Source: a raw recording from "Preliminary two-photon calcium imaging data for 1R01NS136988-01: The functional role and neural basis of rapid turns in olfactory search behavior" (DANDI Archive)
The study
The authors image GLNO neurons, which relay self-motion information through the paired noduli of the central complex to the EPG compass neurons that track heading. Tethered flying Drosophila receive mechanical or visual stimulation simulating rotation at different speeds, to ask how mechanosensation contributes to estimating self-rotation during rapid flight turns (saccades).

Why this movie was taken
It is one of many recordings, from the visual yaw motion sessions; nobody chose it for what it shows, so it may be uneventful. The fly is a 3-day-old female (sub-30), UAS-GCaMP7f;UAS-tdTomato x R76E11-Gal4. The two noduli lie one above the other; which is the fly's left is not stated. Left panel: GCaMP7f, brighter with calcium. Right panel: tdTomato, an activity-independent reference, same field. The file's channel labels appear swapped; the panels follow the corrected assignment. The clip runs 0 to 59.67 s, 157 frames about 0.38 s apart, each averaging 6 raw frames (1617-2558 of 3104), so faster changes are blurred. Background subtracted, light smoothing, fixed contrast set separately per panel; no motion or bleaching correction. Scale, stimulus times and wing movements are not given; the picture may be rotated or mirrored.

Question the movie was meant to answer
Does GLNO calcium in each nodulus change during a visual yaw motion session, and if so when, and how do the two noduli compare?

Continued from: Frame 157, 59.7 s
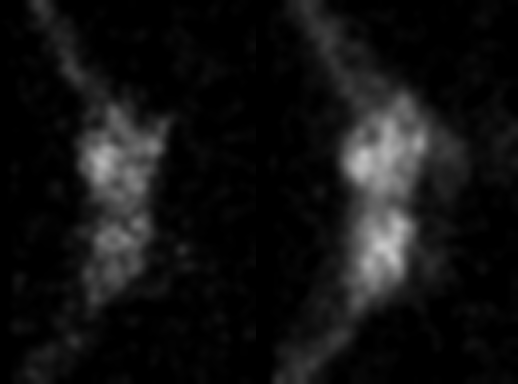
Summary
GLNO neurons bring self-rotation signals into the paired noduli, where, in the fly connectome, they contact the PEN neurons that shift the EPG heading signal; neurons of this class are likely inhibitory (PMC9477501). The left-right difference in their drive could therefore report turn direction and strength. Over this minute, the dominant side alternated repeatedly. The lower nodulus led until about 4 s, the upper at 5-9.6 s, and the lower again from 10.3 s, with a partial lapse at 14.2 s. After a weak balance at 17.2 s, the upper side became strong by 19.1 s and waned by 23.7 s. Lower bursts followed near 24.5 and 29.5 s, separated by a modest joint rise at 27.2 s and weak upper activity. After a balanced second, the upper side led from 31.4 to 35.2 s, and the lower to about 41.7 s, except briefly at 39.4 s. The upper took over by 43.2 s, then both were strongly active at 44.4-46.3 s. After further exchanges, the upper led from 56.2 s, except for a near balance at 57.8 s. Whole arbors changed, sometimes within 0.4 s. The tdTomato channel changed far less, and much of its change followed each side's calcium, probably GCaMP7f light leaking into it, so most swings reflect calcium.

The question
The movie answers this partly. It clearly shows that GLNO calcium changes in each nodulus. Changes are mostly opposite (correlation about -0.8): the lower side dominates at 0, 29.5 and 39.8 s, and the upper at 7-8, 19.1 and 56.2 s. Opposition is not strict, because both are weak at 17.2, 23.7 and 26.8 s, strong together around 45 s, and moderately active at 27.2 and 59.7 s. The lower arbor's higher peaks probably reflect mostly greater expression, since it also has more tdTomato and the peaks nearly match once scaled to it. Brain movement affects some frames, such as 34.8 s, and becomes more frequent after about 44 s; tdTomato also falls over the minute by about 30% in the lower nodulus and 15% in the upper, from bleaching or drift, so late lower-side peaks are underestimated. Five other recordings from the dataset, four visual and one mechanosensory, show the same mostly opposite alternation, so the pattern alone does not point to a visual cause. Without stimulus or wing records, the movie cannot show whether visual yaw motion caused any change, or which turn direction each nodulus prefers.

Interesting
1. Both noduli can be strongly active together (44.4-46.3 s) or weak together (17.2, 26.8 s). A shared drive, perhaps flight state, may add to a push-pull direction signal. I am confident that opposition is not strict, but less sure of true co-activation, because fast alternation could blur together. Faster imaging with wingbeat records would test this.

2. One side can lose much of its activity without its partner rising: the lower at 14.2 s, the upper at 20.7 and 57.8 s. The upper side's main rise near 18.7 s also follows the lower's collapse by over a second. Separate excitatory inputs may matter more than release from inhibition. Confidence is moderate. Silencing GLNO neurons or their inputs on one side while imaging the other would test it.

3. The neurites tend to follow their arbors by about 0.4 s on both sides, and the lower one often outlasts its arbor's activity (14.2, 17.2, 26.8 s), but not at 30.2, 42.5 or 54.7 s. Slower calcium handling there is possible. Confidence is low, because the lag is about one frame and focus varies. Brief optogenetic activation with volumetric, tdTomato-normalised imaging would compare decay in the two compartments.

